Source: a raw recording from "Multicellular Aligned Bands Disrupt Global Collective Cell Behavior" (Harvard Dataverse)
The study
The authors confine primary pig aortic valve interstitial cells to microcontact-printed circular collagen islands, nominally 400 µm across, on polyacrylamide gels of about 20 kPa, and study collective cell behaviour there. Separate experiments follow untreated islands daily, or deplete calcium with EDTA; equal island numbers across experiments need not mean the same island.

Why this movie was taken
It is one of several roughly 24 h time-lapses of untreated islands, made to follow cells between daily images. Cell type is inferred from the paper. Grey is phase contrast. Red is the authors' overlay, inferred to be propidium iodide (dead-cell nuclei), reportedly applied at the start; its brightness is uncalibrated and changes across the whole experiment, so fading does not show recovery or clearance. There are 50 frames; 30 min per frame and about 1 µm per pixel are inferred, with no printed clock or scale. Culture age is unknown and no stimulus is recorded. The crop follows the island, so black margins lie outside the camera field and may hide part of it. Abrupt whole-frame focus or shading changes are artefacts. Grey was divided by each frame's median.

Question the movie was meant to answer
How do the cells in a confined island move and arrange themselves over about a day, and where does red signal appear?

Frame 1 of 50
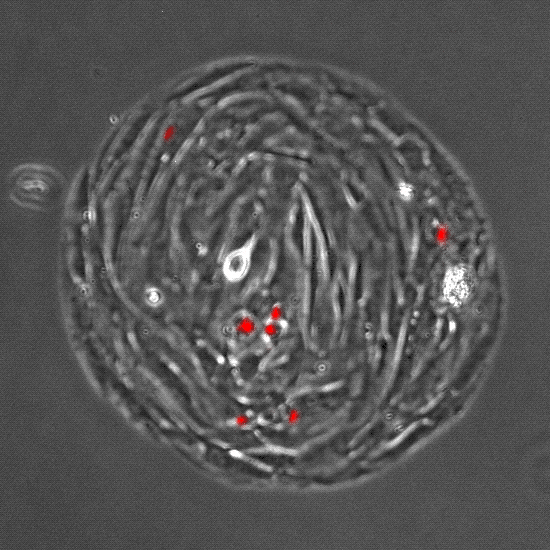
This is a confined colony of primary pig aortic valve interstitial cells, the fibroblast-like cells that make and remodel valve matrix. They adhere through integrins to a printed collagen disc, pull on the soft gel through actomyosin, and are mechanically linked to neighbours. Bare gel gives little adhesion, so the collagen edge acts as a wall. In other spindle-cell cultures, crowded cells align like a nematic liquid crystal, and a circular wall forces orientation defects somewhere inside. The movie asks whether this arrangement keeps flowing or holds for a day, and where cells lose membrane integrity, the condition that lets propidium iodide reach DNA.

The island is already confluent and ordered. Elongated cells run along the rim in a nearly continuous band, while those in the middle lie roughly parallel along one axis. The rim cells arch over one end of that axis and converge at the other, suggesting two comet-like defects, though overlapping layers make this tentative. Seven propidium iodide spots are present: three beside the centre, two in the disordered convergence zone, and two nearer opposite flanks. Some death therefore predates filming, and one frame cannot link it to defects. A bright, rounded cell with a tail near the centre is probably partly detached, dividing or migrating over the layer; it lacks dye.

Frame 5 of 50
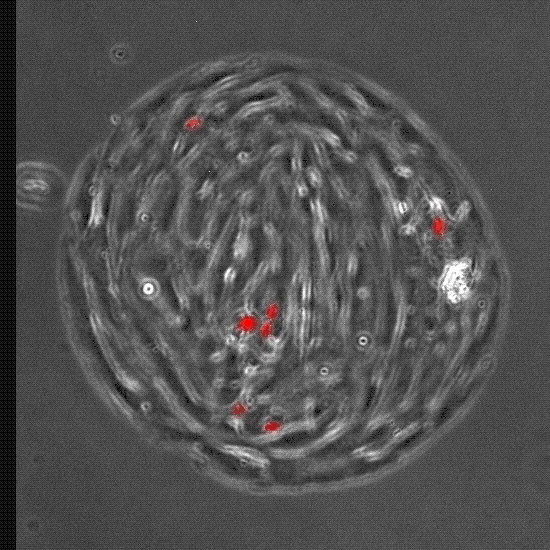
The island keeps its nematic order while individual cells change shape quickly within it. Over about two hours, living cells still arch over one end, run parallel through the middle and converge at the other, so adhesion and crowding hold the pattern. The tailed cell near the centre loses its rounded form within one frame, leaving smaller refractile bodies, without dye, along the local axis; division followed by re-spreading is plausible. Under the arch, another cell rounds, a chain of about four refractile lobes appears, and these flatten by the next frame. Two neighbouring divisions could produce this, though retraction or blebbing could too; no chromosomes are visible.

The same seven propidium iodide nuclei persist, with no new ones. The three central nuclei stay nearly fixed, while one near the rim moves roughly 20 µm along the arch and one in the convergence zone drifts sideways. Dead nuclei cannot crawl, so living neighbours probably carry them. These unequal shifts suggest local flow rather than whole-island rotation.

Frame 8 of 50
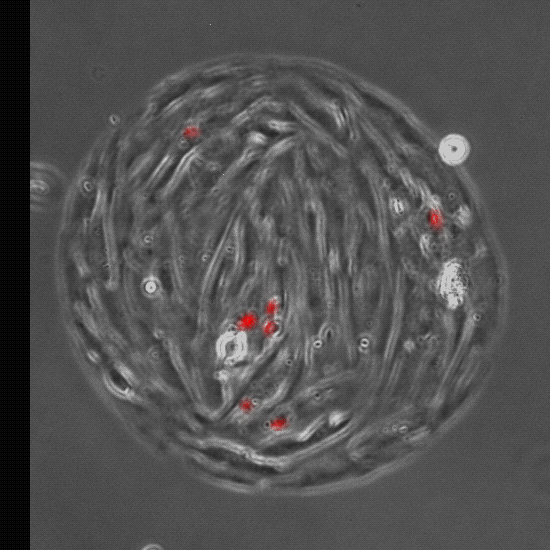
The living cells keep the same nematic layout while the layer slowly turns over around its centre. The arch cells shift and replace one another, yet the arch remains, so it is probably a collective arrangement maintained by crowding. Over about 90 minutes, the three central propidium iodide nuclei barely move, while the four outer ones drift steadily by roughly 7–9 µm, all in the same rotational sense. Living neighbours probably carry them, so the earlier preference for purely local flow now needs softening: slow peripheral circulation is possible, although a refractile clump on one flank does not follow.

Beside the central dead nuclei, cell material with a bright, irregular outline draws in over successive frames to a round, refractile body. Loss of adhesion with cortical contraction would do this; mitotic rounding and early extrusion both fit. Another round body appears abruptly at the rim, either a detaching cell or one settling from the medium. Neither takes up dye, and the count stays at seven.

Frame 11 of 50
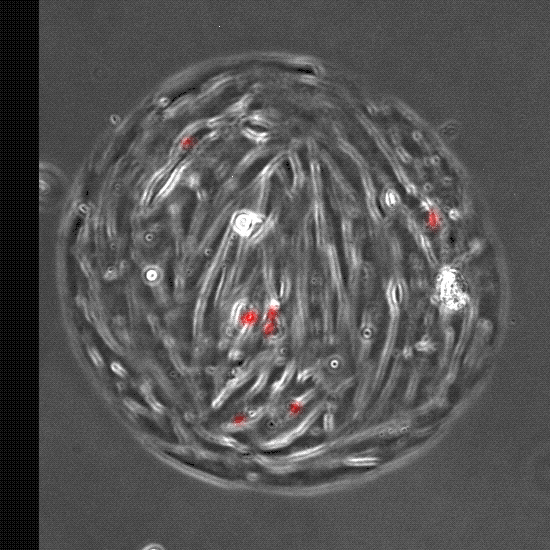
The interstitial cells are probably still dividing within the confluent layer. On one flank, two equal round bodies appear touching, stacked along the local alignment axis, and within one frame one is replaced by a spindle with a long process while the other flattens out of view. A similar doublet comes and goes near the opposite rim. Division followed by re-spreading along the neighbours fits best, though no chromosomes are visible. The round body beside the central dead nuclei instead becomes a cluster of lobes before flattening, so blebbing, division or both remain possible. Another dye-free cell rounds up under the arch and keeps a tail. The loose-looking body at the rim vanishes within a frame, suggesting poor attachment.

The arch persists, but the convergence zone shears: its two propidium iodide nuclei move about 15 and 20 µm in roughly opposite directions, while the central three stay nearly fixed. This weakens my earlier suggestion of uniform peripheral circulation and favours local flow. No new dead nuclei appear.

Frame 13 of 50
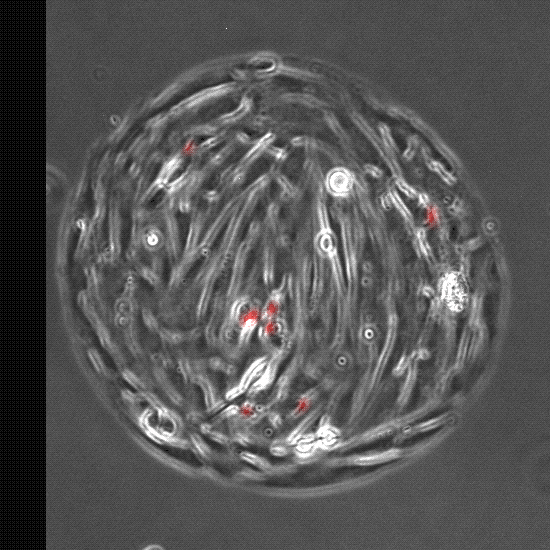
The island keeps remodelling cell by cell inside its stable layout, with a burst of rounding. Within about an hour, two smooth, ring-like cells appear, one on the rim and one beside a dead nucleus in the convergence zone. The latter re-extends by the next frame into a spindle with a thin trailing process along its neighbours; the rim cell flattens and shows an internal boundary, possibly cleavage. Beneath the arch flank, a spindle becomes a paired body, then lengthens again, and a doublet forms near the convergence edge. Cortical rounding, division and re-adhesion fit best, but retraction without division remains possible, especially for the single spindle. Another ring-like cell has just appeared below the arch.

None of these takes up propidium iodide, so rounding has not led to detectable death here. The seven dead nuclei persist. The two in the convergence zone now move the same way, mostly in the last half-hour as the neighbouring cell re-extends, so the earlier opposed shear was transient. All four outer nuclei shift in one rotational sense, though unevenly, keeping weak circulation plausible.

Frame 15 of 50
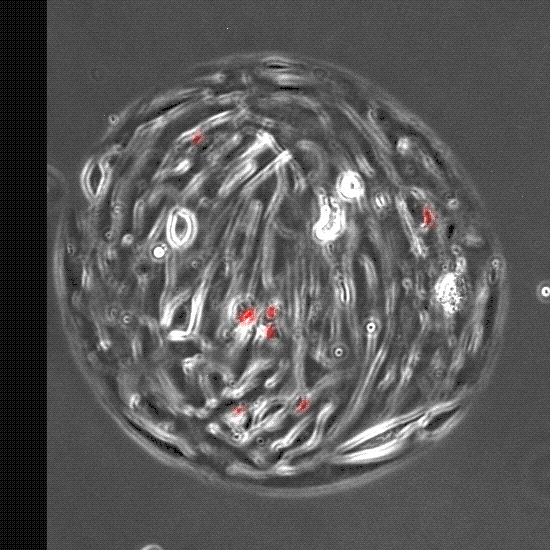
The island continues to replace rounded cells with spread ones, and the cells round asynchronously. The ring-like cell below the arch shows two internal lobes after half an hour, which suggests cleavage, but it then becomes one bright, uneven body, so daughters are unproven. Beside it, a spindle with a small bulge swells while keeping its processes, then gathers into a compact, kidney-shaped body. That sequence fits mitotic rounding, in which adhesions loosen and the cortex contracts; retraction without division would look similar. A lens-shaped rim cell and another on the same flank also round, while the convergence-zone doublet and the earlier rim cell flatten, the former among oblique spindles.

Under the arch, axial cells now meet their neighbours at a sharp angle, a kink consistent with an orientation defect.

The seven propidium iodide nuclei remain, with none added. The one on the arch moves about 10 µm and one in the convergence zone about 7 µm, while its partner barely moves. Transport by neighbours therefore remains local, with any circulation weak.

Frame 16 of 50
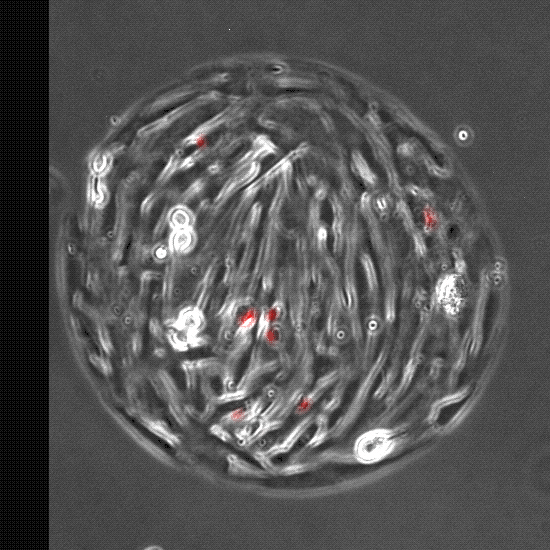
The interstitial cells now give their clearest evidence of division inside the confluent layer. The smooth, oval cell on one flank becomes two equal round bodies pressed together along its former long axis, as expected from cytokinesis after mitotic rounding. The lens-shaped rim cell likewise becomes two bright bodies in a row along the collagen edge, still linked by a thin bridge, so neighbours or the boundary may orient division. Chromosomes remain unseen.

Rounding is also starting elsewhere: near the convergence zone, the long rim cell retracts into an ovoid with a short tail, while an angular cell beside the parallel region collapses into a lobed cluster, where blebbing is as plausible as division. The two rounded cells below the arch flatten, leaving a short spindle and a small bright remnant, but I cannot trace daughters.

All seven propidium iodide nuclei persist, and none of the rounding cells takes up dye. One convergence-zone nucleus shifts slightly; the others barely move, so transport stays local while the sharp kink under the arch persists.

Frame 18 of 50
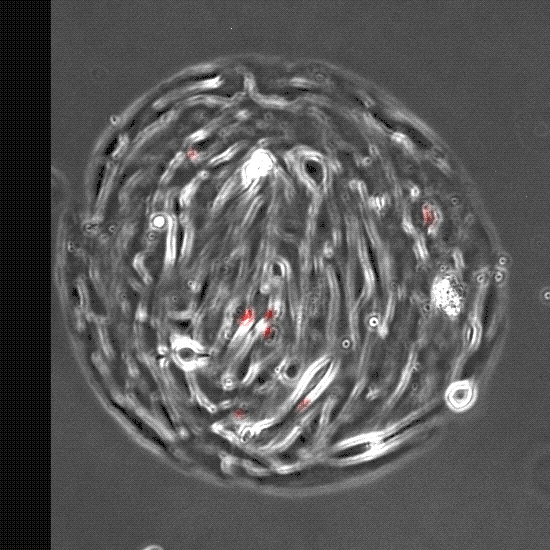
The flank pair now strengthens the case for division: within half an hour its two round bodies become parallel spindles side by side, and they stay that way. Daughters re-adhering and polarising along neighbouring cells would do this. The rim pair also flattens into the circumferential band. The retracted cell near the convergence zone re-elongates along the collagen edge, with two crossing spindles where it was, although these could include a pre-existing neighbour. The lobed cluster becomes elongated spindles, so its earlier shape did not mark lasting detachment.

New rounding follows at once. A cell at the kink under the arch forms a ring, then a compact bright body. A spindle-shaped rim cell becomes a smooth sphere, and a cell beside the former cluster contracts while keeping processes across the local axis. Mitosis is plausible in each, but unproven.

All seven propidium iodide nuclei remain, with no additions. Only the arch nucleus shifts clearly, roughly 13 µm toward the flank, mostly in the last half-hour, so neighbours probably carry it locally.

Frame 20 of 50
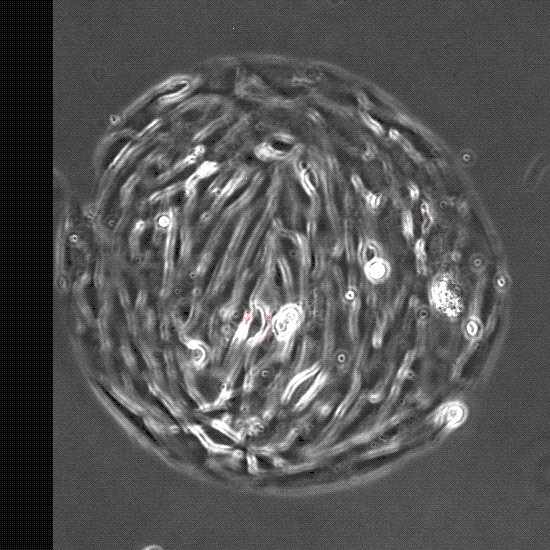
The living cells keep cycling quickly through rounding and spreading while their nematic scaffold persists. At the kink under the arch, the compact cell spreads within half an hour as its neighbour rounds, then that cell flattens too, leaving a short transverse body and a nearby spindle. Axial cells fan out from this point in an inverted V, supporting a comet-like defect that survives local remodelling; the rounding there does not prove the defect triggers it.

The contracted cell with crosswise processes swells into a lobed body, then leaves a small crescent among spread cells; division or blebbing could do this. On the opposite side of the parallel region, a new ring-like cell becomes a bright sphere beside a smaller ring. Another cell gathers abruptly beside the central dead nuclei. The rim sphere slips roughly 20 µm along the edge, suggesting weak adhesion.

No new propidium iodide spots appear. The overlay dims everywhere, and the arch nucleus and both convergence-zone nuclei are close to the detection limit, so their faintness does not show clearance.

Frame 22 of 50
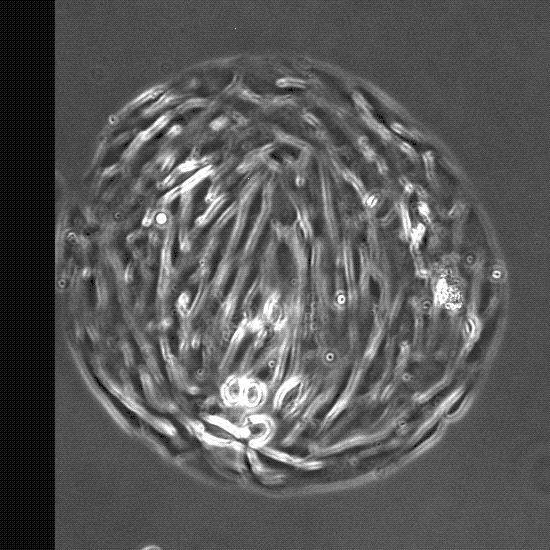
The living cells carry on rounding and re-spreading, and the busiest site is now the convergence zone. Two equal round bodies appear there, pressed together across the local axis, where half an hour earlier only thin processes and a small bright knob were visible. Mitotic rounding and cytokinesis fitting between two frames is plausible, but two neighbours rounding together would look alike. Just beyond them, a curled, C-shaped body replaces a lobed patch, perhaps a retracting cell.

Elsewhere cells re-spread. The compact cell beside the centre opens into looped processes within half an hour, then flattens among spindles. The rim sphere elongates along the collagen edge and merges into the band, so my inference of weak adhesion now looks less likely. The bright sphere beside the parallel region vanishes in one frame, by spreading or detaching.

The fan below the arch persists, so the defect outlasts this turnover. Propidium iodide is no longer detectable anywhere; with the overlay fading, this says nothing about clearance and new deaths could be missed.

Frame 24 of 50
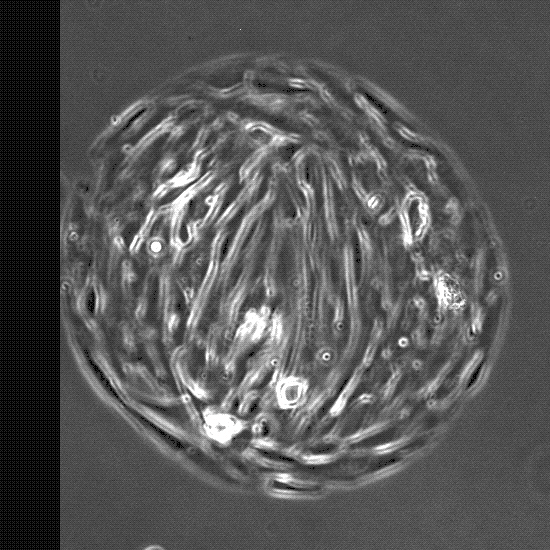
The convergence zone completes one round of rounding and re-spreading while neighbouring cells begin another. The paired round bodies flatten unequally: after half an hour one small ring remains beneath bright lobes, and after an hour only short, oblique spindles occupy the site. Daughters re-adhering would do this, but so would two retracted cells re-spreading. Next to them, an oval cell draws up into a compact ring, and a lens-shaped spindle contracts within half an hour into a bright, tailed body; mitotic rounding or simple retraction fits both. The C-shaped cell opens and is lost from view.

At the rim beyond, cells crossing the edge give way to a long cell lying along it, restoring the circumferential band, probably through crowding and boundary guidance.

A small, smooth sphere on the flank travels roughly 30 µm over the hour, away from the arch, while the fan of axial cells stays put. It is probably a loose body carried on top, not evidence of whole-layer flow. Propidium iodide remains undetectable, so survival cannot be judged.

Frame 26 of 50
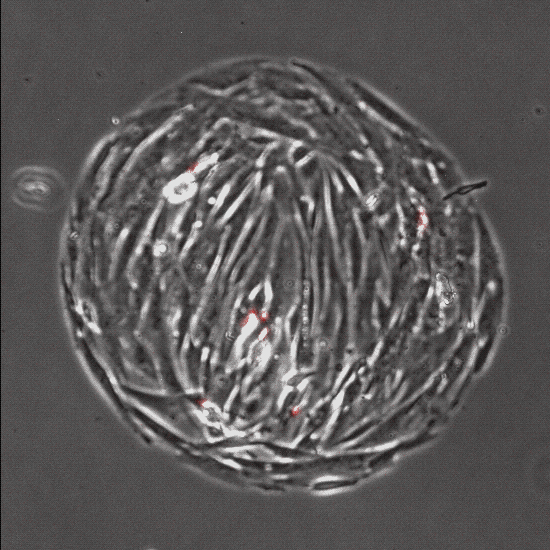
The same seven dead cells have probably stayed in the island all along. Propidium iodide is detectable again at seven sites in nearly the earlier layout: three beside the centre, two in the convergence zone and one on each flank, although one convergence-zone site now lies about 35 µm nearer the flank than when last seen, so local transport went on unseen. This supports overlay fading over clearance, though the unseen interval means individual identities and replacement by new deaths cannot be settled. Focus and shading also jump here, so the apparent sharpening of the spindles is not biological.

Living cells keep rounding and re-spreading. The convergence-zone ring becomes two stacked lobes, then short oblique spindles, which fits cytokinesis; the bright, tailed cell beside it lengthens and flattens. On the arch flank, a spindle gathers into a ring within half an hour and stays compact, with its tail along the local axis. Mitotic rounding or retraction fits; the dye lies beside its tail, so it need not be dying.

The wandering sphere almost stops, perhaps snagged. Axial cells still fan out beneath the arch, so the defect persists.

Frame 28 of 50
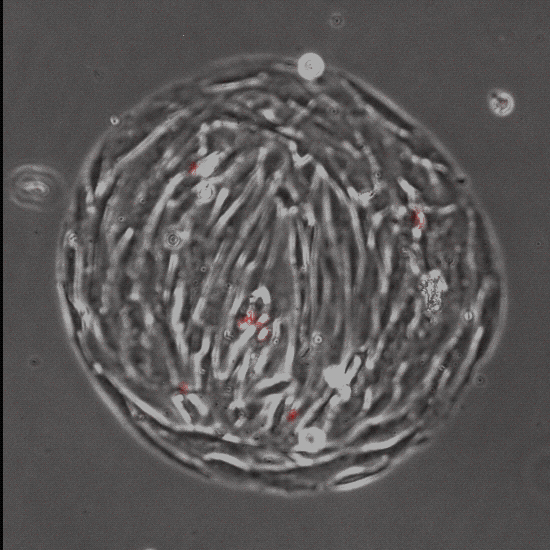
Rounding continues in the convergence zone, and a poorly attached population now appears at the island's edge. A spindle near the convergence zone gathers into a smooth ring within half an hour, then becomes a lobed body with oblique processes. Cytokinesis or re-spreading fits, but clipped highlights hide internal boundaries. A second ring forms nearer the rim band as the first changes. The arch-flank ring opens into spindles within half an hour, without gaining dye.

Two round bodies appear abruptly in the last half-hour: one straddles the collagen edge, and the other sits on bare gel with a faint propidium iodide signal inside. The latter is probably a dead cell, shed from this island or settled from the medium; its origin was not seen.

All seven island dead nuclei remain. One convergence-zone nucleus moves roughly 20 µm toward the flank, mostly in the last half-hour, beside spindles that have just rearranged, while its partner shifts little. Local transport is therefore uneven and episodic. The axial fan persists, and the wandering sphere moves again, so any snag was brief.

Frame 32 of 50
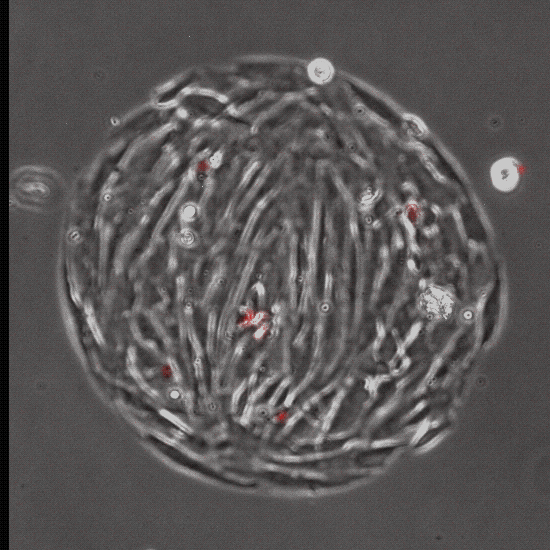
The convergence zone calms as its rounded cells re-spread, leaving a clearer nematic layout. The ring by the rim band becomes lobed within half an hour and is flat by the next frame. Its lobed neighbour also flattens, and looped, branching processes later occupy its site; re-adhesion fits, but daughters are untraceable. Spindles now lean together from both sides toward one point there, supporting the tentative second comet-like defect. The fan under the arch persists, though its apex looks blunter. Rounding continues elsewhere: a cell beside the wandering sphere draws up into a compact ball.

All seven island dead nuclei remain. One in the convergence zone moves about 20 µm outward, mostly in the last half-hour, while the others shift less and not all in one rotational sense, so uneven local transport still fits best.

The dye-bearing body on bare gel disappears as a similar one appears at the rim, with a comparably faint propidium iodide signal over the next hour or so, so it is probably the same body resettling. The smooth sphere astride the collagen edge stays round and dye-free throughout. Another sphere then appears on the gel, with propidium iodide offset from it, perhaps a loose dead cell moving between exposures.

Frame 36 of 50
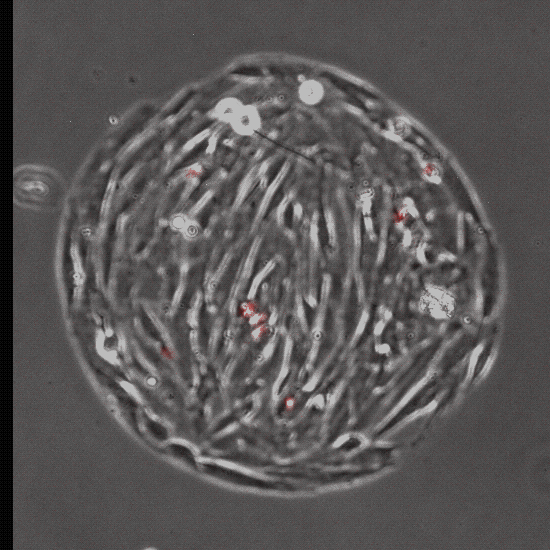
A living cell under the arch gives the clearest division so far. Its long, bright form retracts within half an hour into a large ring, compacts, then becomes two equal touching bodies by the end. A thin process keeps it tethered toward the centre, and the pair lies nearly along this line. In other adherent cells, edge retraction with its fibres correlates with the spindle axis (PMC4910015), though some spindles find the cell's long axis without such cues (PMC7521479); chromosomes remain unseen here.

At the rim, the sphere on bare gel is gone within half an hour, replaced by two ring-like bodies at the collagen edge, one with propidium iodide. Both elongate within the next half-hour. One then merges into the rim band, while the other gives way to a smaller, compact body that keeps the dye. Spreading requires living adhesion, so my loose dead cell was probably a living one carrying dead material, which stayed compact; division is possible, but identity is unproven.

That rim signal makes eight within the island, without a death seen there. The outer nuclei shift up to about 15 µm, in conflicting rotational senses, arguing against whole-island rotation. The axial fan persists, while the convergence zone's looped processes stretch, then break up.

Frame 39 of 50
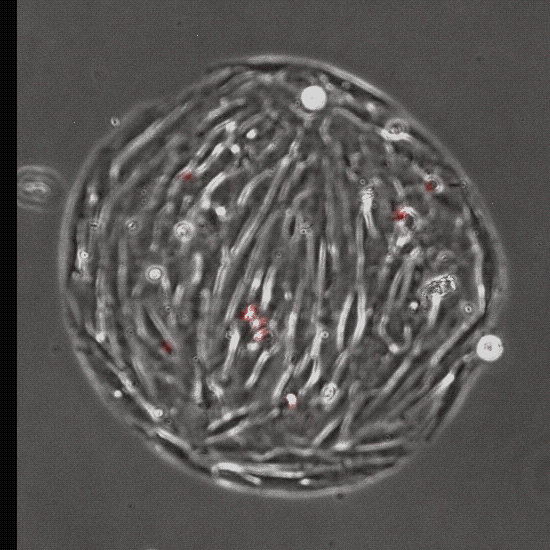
The pair under the arch now behaves like two daughter cells separating. They stay touching for half an hour while the tether shortens; half an hour later, one rough, flattening body remains near the division site and a rounded body sits about 85 µm away, where the tether ended. Both then flatten. A daughter probably pulled itself along its retraction fibre, as other adherent cells can, though a different cell rounding at the anchor would look similar.

Beside the arch-flank dead nucleus, another cell rounds, splits into lobes and spreads. On the opposite flank, a rim spindle contracts into a smooth sphere on the collagen edge and stays round, so mitosis or partial detachment is possible. The wandering sphere's doublet separates to about 45 µm, which suggests unattached neighbours rather than a division.

The axial fan now meets at a sharper point nearer the rim, so the defect probably shifts without being lost. All eight propidium iodide sites persist; only the rim one moves clearly, about 15 µm along the edge.

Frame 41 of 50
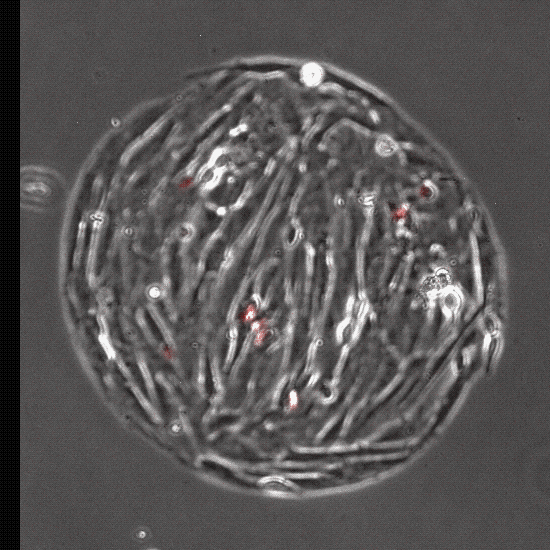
The rim cell now behaves like a dividing cell, which favours mitosis over my alternative of partial detachment. Its smooth sphere becomes two touching bodies within half an hour, and by the next frame these are elongated profiles along the collagen edge. In the parallel region, neighbouring spindles give way to two bright lobes stacked along the local axis, then looped, spreading forms. Cytokinesis would do this, although two neighbours retracting together would look alike. A lobed cell on the arch flank also rounds and starts to spread beside its dead nucleus.

The smooth sphere at the fan's apex stays round while moving about 20 µm outward to the rim, so it is probably weakly attached. Axial cells persist on one side of the apex, but a flatter patch interrupts the other, making the defect less symmetric.

All eight propidium iodide sites persist, with small, uneven shifts. A possible faint signal appears inside one loose sphere; this suggests it may be dying, but is too weak to count.

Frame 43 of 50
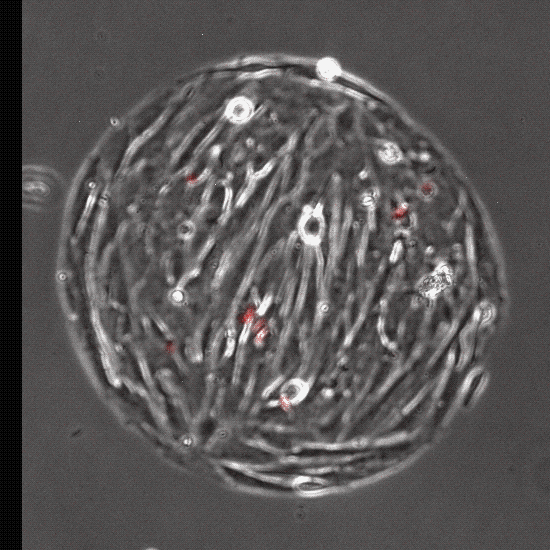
The cells keep rounding inside the aligned layer. In the parallel region, a spindle thickens, then within half an hour draws into a large oval ring with short processes at one end and a long tail along the local axis. Mitotic rounding on retraction fibres fits best, as under the arch earlier, but cleavage is not yet visible. Two more rings form in the same half-hour, one from a bright spindle under the arch and one beside a convergence-zone dead nucleus, which shifts about 10 µm sideways, probably nudged. The lobed arch-flank cell spreads into branched processes. The ring beside the granular clump becomes two touching lobes within half an hour, then disappears by the next frame; cytokinesis followed by flattening or detachment would do this.

The rim pair separates along the collagen edge to about 70 µm, as migrating daughters might, although the outer body may be only loosely attached. Spindles still converge near both ends of the axis, so the two-defect layout probably persists. No new propidium iodide sites appear, and the fresh rings contain no dye.

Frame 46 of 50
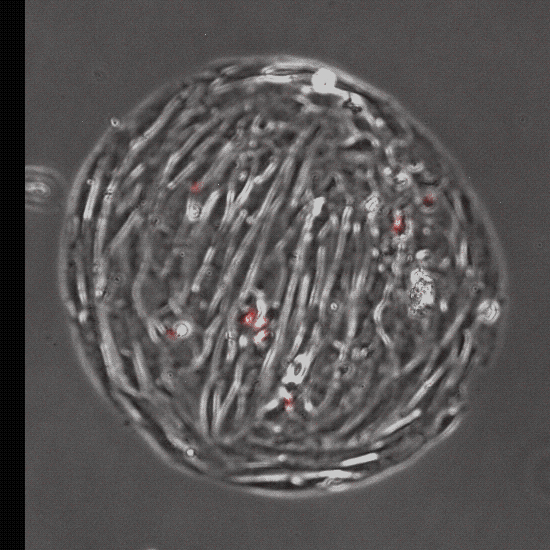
The cells that had rounded now re-spread into the aligned layer, with the clearest division-like sequence at the collagen edge. In the convergence rim band, a lens-shaped cell rounds within half an hour, becomes two lobes side by side along the edge, then gives way to flattened circumferential spindles. Cytokinesis oriented by the boundary fits well. The ring under the arch becomes stacked lobes and flattens, also consistent with division. The large oval ring in the parallel region opens into beaded, branching outlines within half an hour, then axial spindles; no paired stage was caught, so simple re-spreading remains possible.

The earlier rim pair part company in behaviour. The lens-shaped body flattens into the edge, so it was probably attached, while its partner rounds into a smooth sphere for at least half an hour and is still compact at the end, so that one may be poorly spread.

The layer keeps its axis, although a branched cell now crosses beneath the arch and blurs the fan's apex. All eight propidium iodide sites persist. Four outer nuclei move roughly 10–15 µm, but the two on one flank move toward each other, again favouring local transport over whole-island rotation.

